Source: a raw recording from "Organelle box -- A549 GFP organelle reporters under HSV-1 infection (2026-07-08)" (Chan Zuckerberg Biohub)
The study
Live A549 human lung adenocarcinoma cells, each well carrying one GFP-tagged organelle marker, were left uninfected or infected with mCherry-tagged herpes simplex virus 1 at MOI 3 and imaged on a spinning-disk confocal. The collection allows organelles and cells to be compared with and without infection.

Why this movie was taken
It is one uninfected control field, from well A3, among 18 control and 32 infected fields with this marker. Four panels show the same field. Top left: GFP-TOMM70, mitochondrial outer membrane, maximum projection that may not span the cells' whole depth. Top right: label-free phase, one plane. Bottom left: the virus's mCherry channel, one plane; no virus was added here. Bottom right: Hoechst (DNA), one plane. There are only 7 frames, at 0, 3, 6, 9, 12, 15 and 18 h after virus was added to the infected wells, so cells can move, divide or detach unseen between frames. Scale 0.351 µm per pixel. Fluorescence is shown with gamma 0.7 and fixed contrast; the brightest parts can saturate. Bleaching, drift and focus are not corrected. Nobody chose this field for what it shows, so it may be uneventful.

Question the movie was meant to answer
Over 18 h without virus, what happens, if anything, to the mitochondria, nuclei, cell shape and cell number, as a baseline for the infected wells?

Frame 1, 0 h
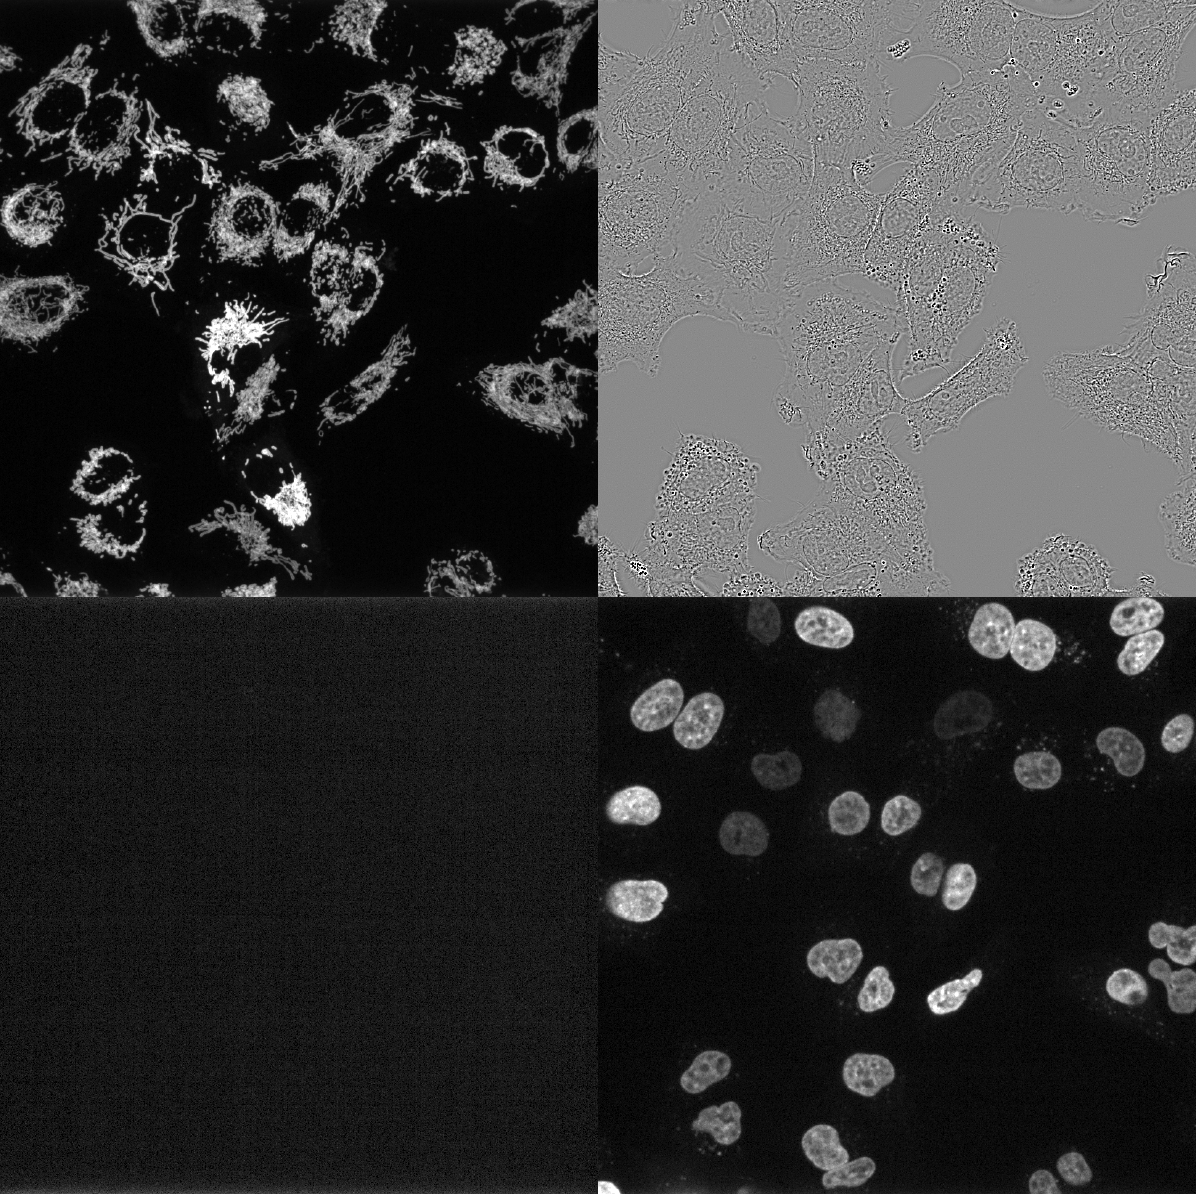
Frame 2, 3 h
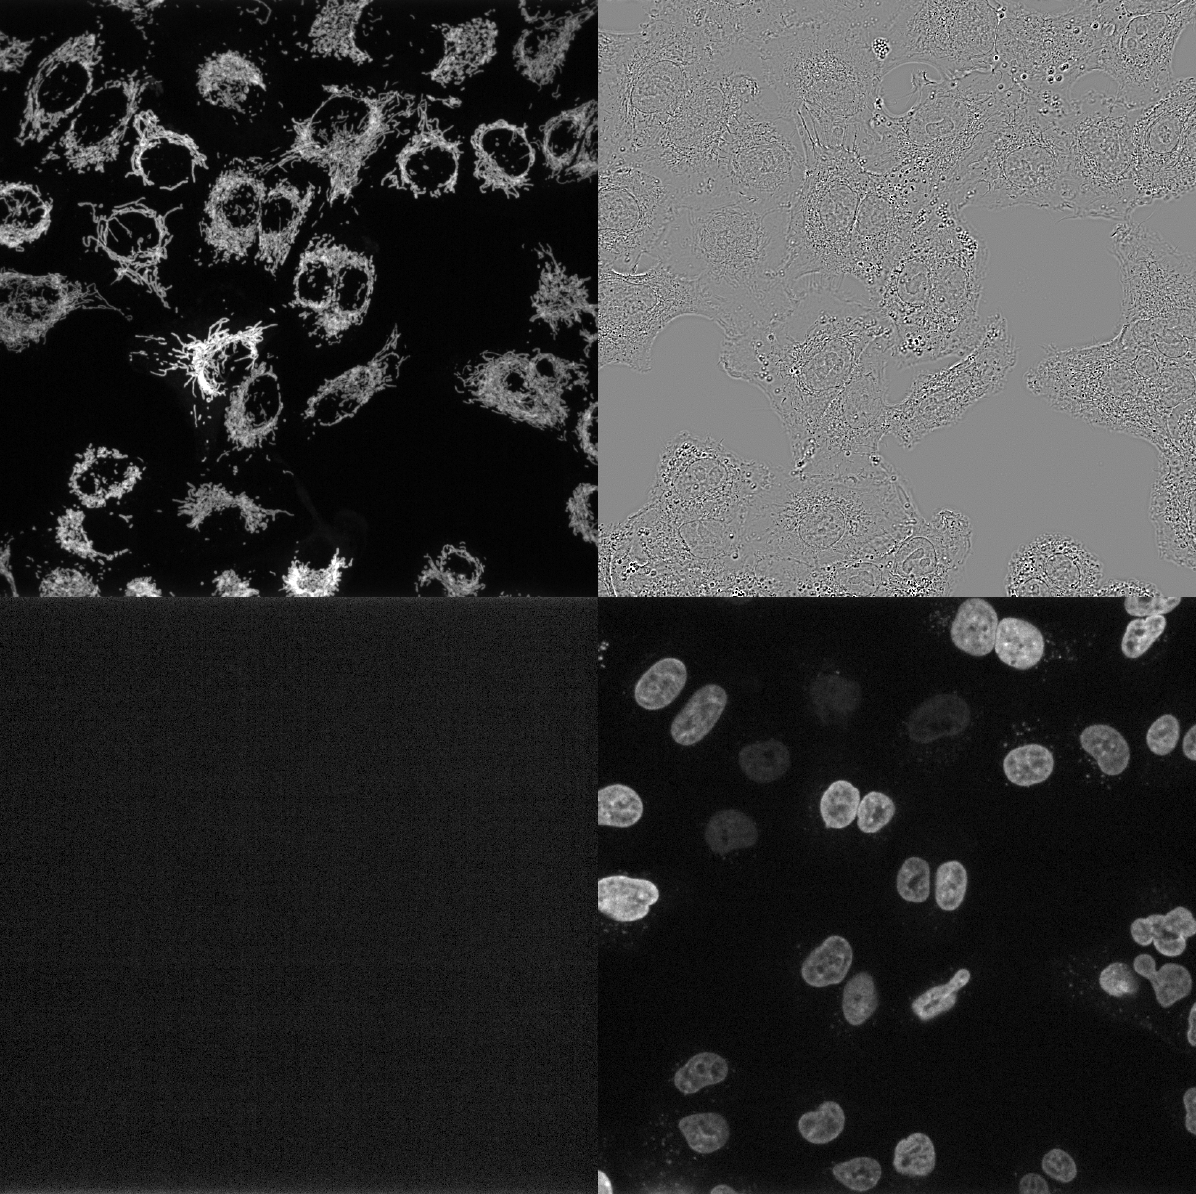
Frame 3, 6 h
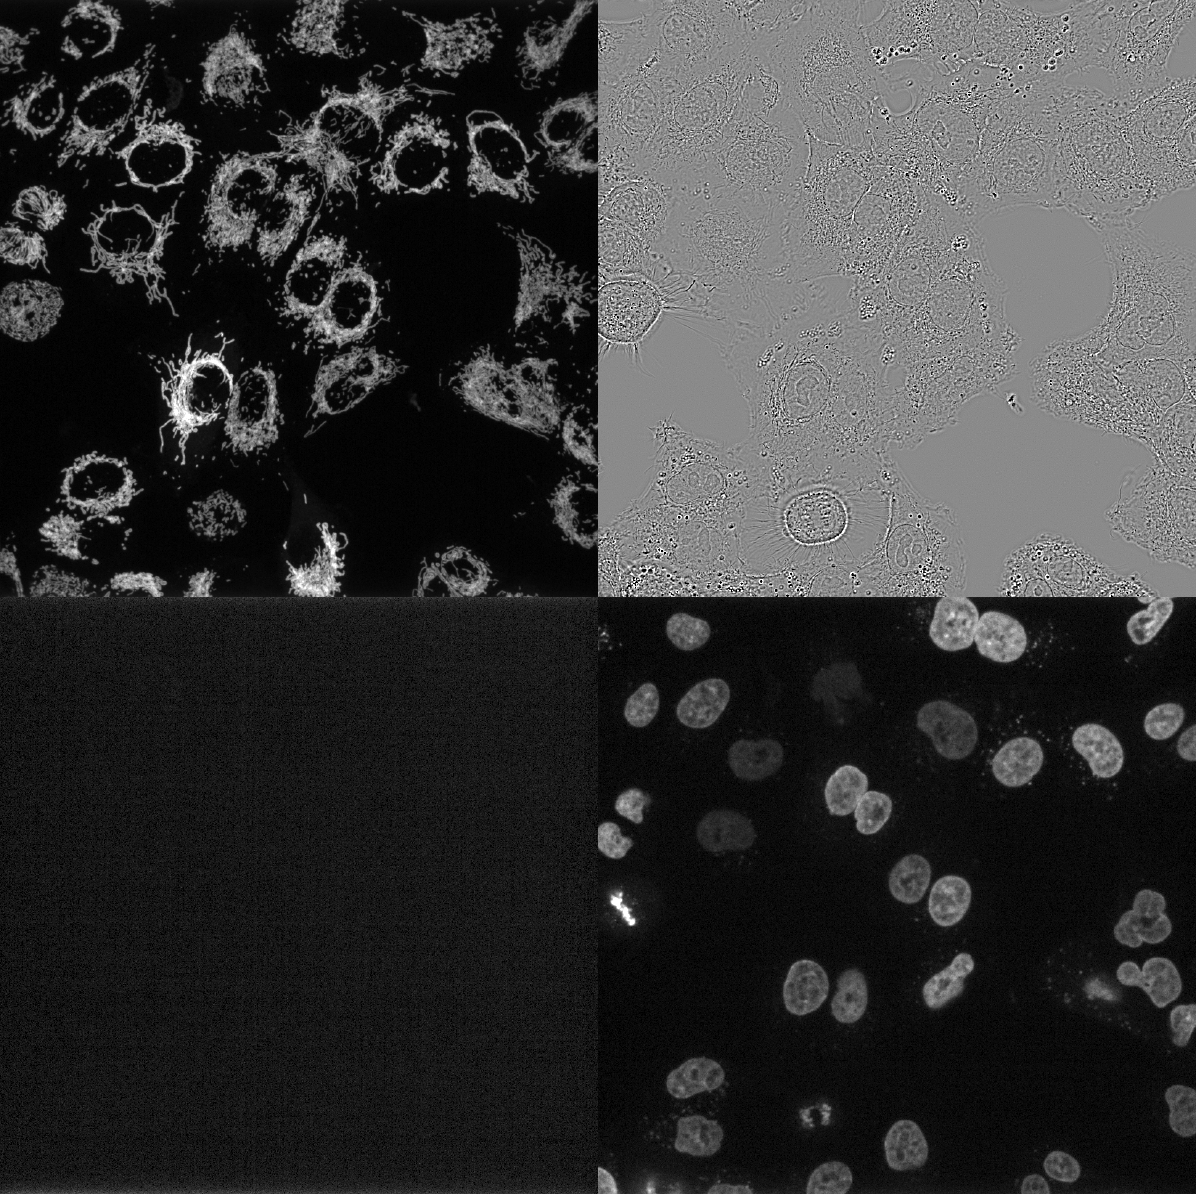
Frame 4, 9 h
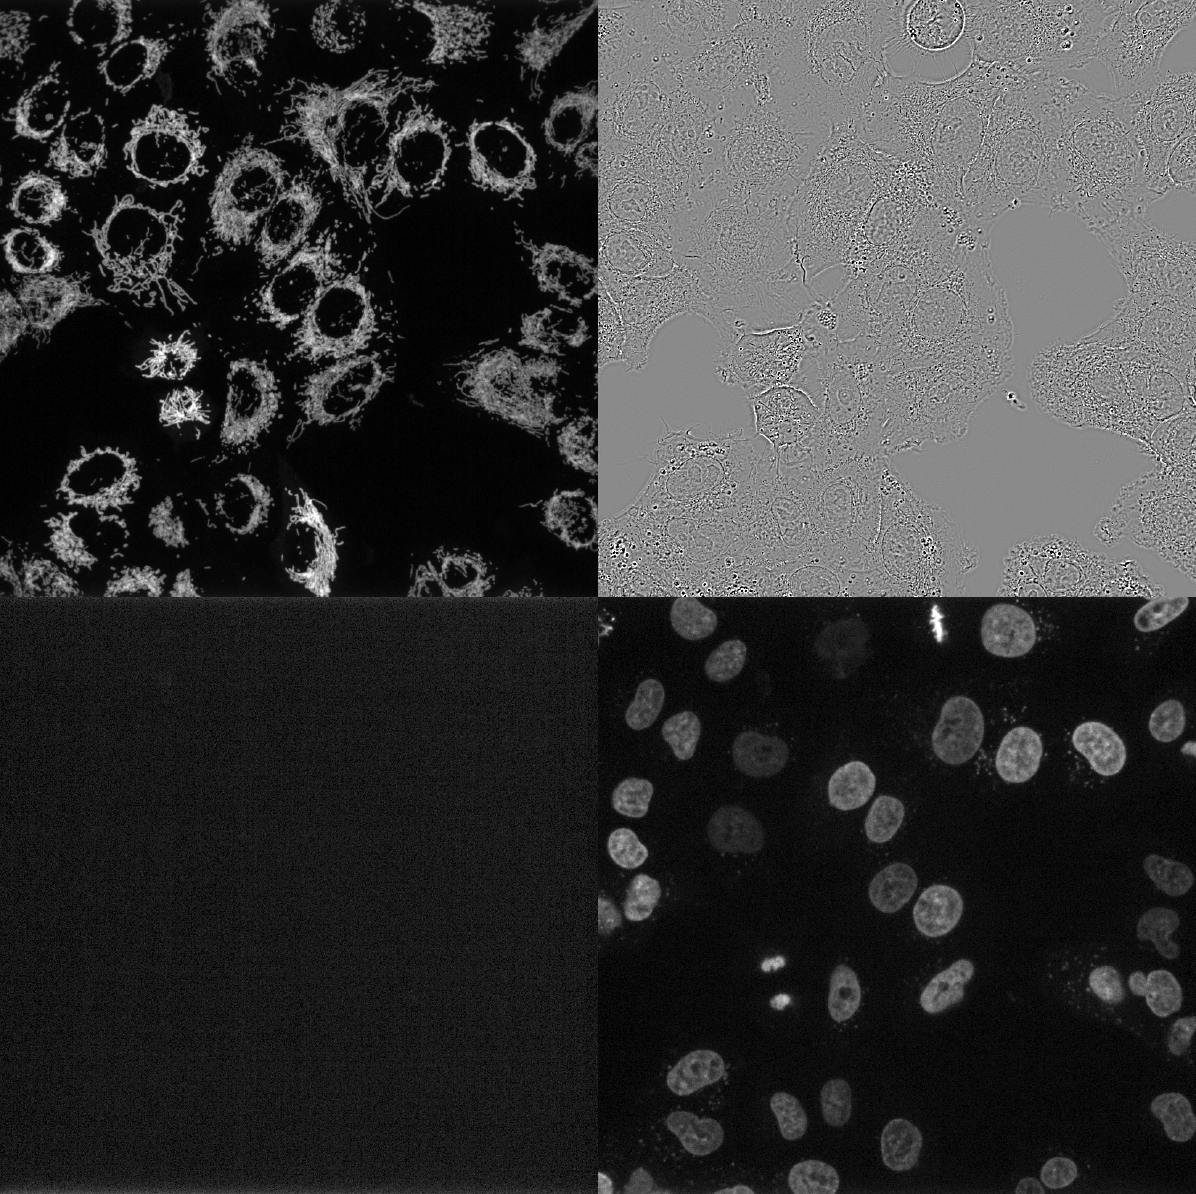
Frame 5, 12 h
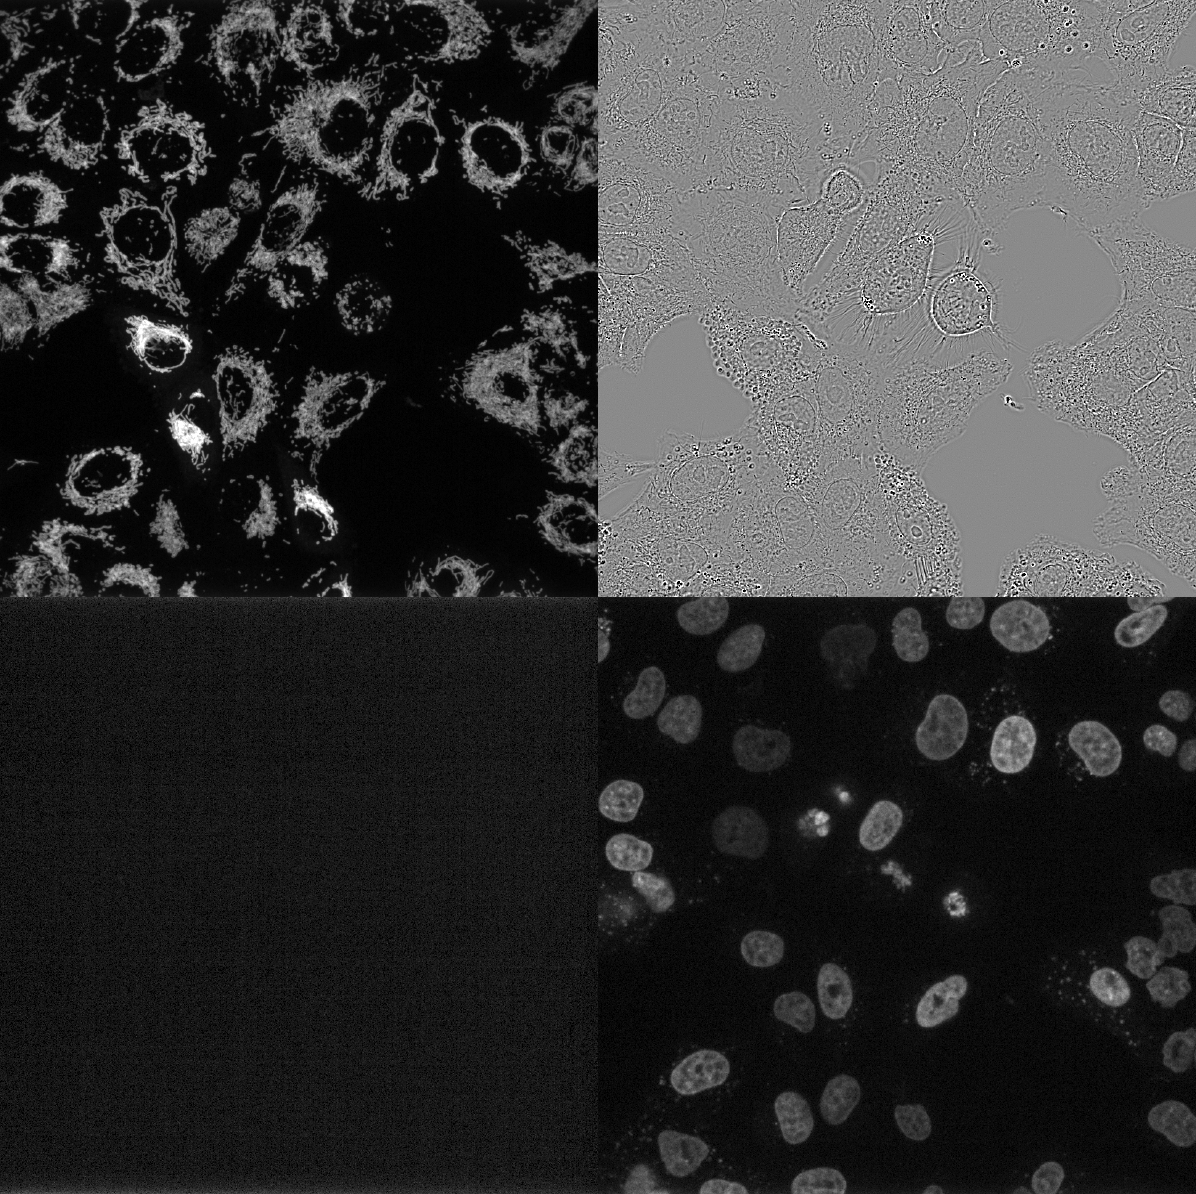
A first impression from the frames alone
A weak-Hoechst state persists in particular cells and appears to pass to daughters, but it can also shift. Seen: a few nuclei stay much dimmer than neighbours in the same plane for many hours. Two dim mothers, probably three, gave daughters that were also dim. One initially dim cell rose to typical level by 12 h, and its probable daughters were dim again at 15 h. Known: A549 cells can efflux Hoechst, for example through ABCG2. Inference: a semi-heritable transporter state could explain both persistence and drift. If so, Hoechst intensity is a poor measure of DNA content, cell cycle or infection effects in these wells.

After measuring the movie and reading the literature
Faintly DNA-stained cancer cells have faintly stained daughters
In uninfected lung-cancer cells the strength of a DNA dye differs several-fold between nuclei, lasts for hours and carries through cell division, so dim mothers had dim daughters in all five clear cases; why was not tested, and shared dye is enough to explain the likeness at birth.

The pump explanation cannot be tested here: there is no inhibitor, no DNA restain, no ABCG2 signal and no Hoechst z-stack. What can be tested is whether dimness belongs to particular cells and survives division, and it does.

In the main field, nuclei A and B stay at 0.20-0.38 of the frame median for 12-15 h beside much brighter nuclei in the same plane, and A is as sharp-edged as typical nuclei. Both divide into dim daughters. Across four control fields with 32 eye-vetted divisions, all five mothers below half the median had two daughters below 0.6 of it, against one of 26 mothers at or above 0.6 with any such daughter. One of the five, in D3_8, nevertheless rose about two-fold relative to the median. The relation is graded, not confined to odd cells: mother-daughter rho is 0.93 and sister r 0.91.

The state also shifts. D rises from 0.12 to 1.0 of the median by 12 h, and two dim nuclei occupy its place at 15 h, but its mitosis fell between frames, so that lineage is probable. C, the reader's likely third dim mother, is lobed and soft-edged and its progeny cannot be assigned.

Several results restrain the interpretation. Pooled sisters are more alike than nearest neighbours (0.12 against 0.33 log units, p=0.001), but only in 22 of 32 pairs, and only one field of four shows it alone. Division adds no memory beyond that of undivided cells (r 0.89 against 0.88 over 3 h). Daughters share one mother's stained chromosomes, so their likeness at birth would follow from dye alone. Sister r falls to about 0.4 by 9 h (n=10), close to independent drift; the 6 h value is higher than drift predicts, a weak hint only. Dim cells did not lose dye faster in the first 3 h. Gains of over 1.4-fold occur in 11 of 271 non-dividing 6 h windows, suggesting exchange with free dye, but losses occur in 66.

Could the imaging make this? The Hoechst panel is one slice, so nuclear height and thickness can dim a nucleus and may contribute to C, D and the D3_8 mother. The GFP maximum projection does not enter the measurement. Fixed display contrast and gamma alter ratios, not order.

The nearest work opened, PMC5113006, already shows in A549 a continuous, changeable, ABCG2-linked spread in Hoechst staining, and PMC6123973 warns about variable efflux in live DNA measurement. What remains is a direct lineage view of a familiar behaviour, and a practical caution: single-plane Hoechst intensity in these control fields is a poor measure of DNA content.

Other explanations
1. Passive carry-over of unequal initial dye loading. For: likeness at birth, no extra memory at division, falls outnumber rises 66 to 11. Against: some nuclei gain signal (D 3.5-fold in 6 h). About 40% as the whole account, overlapping with the best explanation.

2. Focal plane or nuclear thickness in the single Hoechst slice. For: only one plane; C is soft; the large dim D3_8 mother (49) gave daughters of 110 and 103; D's shift could be partly this. Against: A and D are as sharp as typical nuclei and bright nuclei share the plane. About 10% as main cause.

3. DNA content or cell cycle. Against: 5-fold spread; weak, inconsistent intensity-area relation (rho -0.38 to 0.23); dim nuclei are large. About 5%.

4. Local shading or neighbourhood. For: 10 of 32 sister pairs are no closer than neighbours and neighbours are closer than random cells. Against: very bright and dim nuclei adjoin; pooled sisters beat neighbours. Kinship of neighbours could also explain it. About 5%.

5. Linking errors over 3 h gaps. Linking ignored intensity and pairs were viewed, but by one viewer; D and some closely spaced pairs remain uncertain. The stricter 22 pairs give the same result.

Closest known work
PMC5113006 (opened at passages), nearest: A549 stained with Hoechst 33342; side-population size tracks ABCG2; staining is continuous, not two classes; size varies from 2% after passage to about 20%; surviving clones from single high- or low-ABCG2 cells contain both types after 30 days. Same: line, dye, continuous and changeable dimness. Left as new: direct mother-daughter and sister comparison over hours in attached cells, with no test of ABCG2.

PMC2234429 (opened at passages): A549 side population sorted by Hoechst, ABCG2 about 2.5-fold up; no lineage.

PMC6123973 (opened at passages): live Hoechst DNA measurement; says live cells efflux the dye to varying degrees, advises efflux inhibitors for precise staging and mentions z-stacks for cell height. It already gives the finding's practical caution.

PMC11468280 (opened at one keyword passage): live Hoechst imaging for days; nothing on lineage in that passage.

PMC6000669 (abstract only): A549 side population 5.93%, 0.32% with verapamil.

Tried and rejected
- Defocus as sole cause: rejected for A and D, less clear for B, not rejected for C.
- DNA content judged by area: no consistent relation.
- Dim cells losing dye faster in the first 3 h, as a pump might predict: no significant relation in 4 of 4 controls (p 0.09-0.44). This goes against, or at least does not help, the pump reading; bright nuclei partly saturate at 0 h.
- Division adding memory beyond undivided persistence: not found.
- Sister-versus-neighbour within single fields: significant in 1 of 4.
- 66 automatic division candidates, 32 kept by eye. Cells within fields, and fields within two wells, are not independent, so p values overstate certainty.
- Late spread is narrower in the two infected fields (15-18 h CV 0.31-0.40, controls 0.42-0.57); not pursued, as infection changes nuclei.

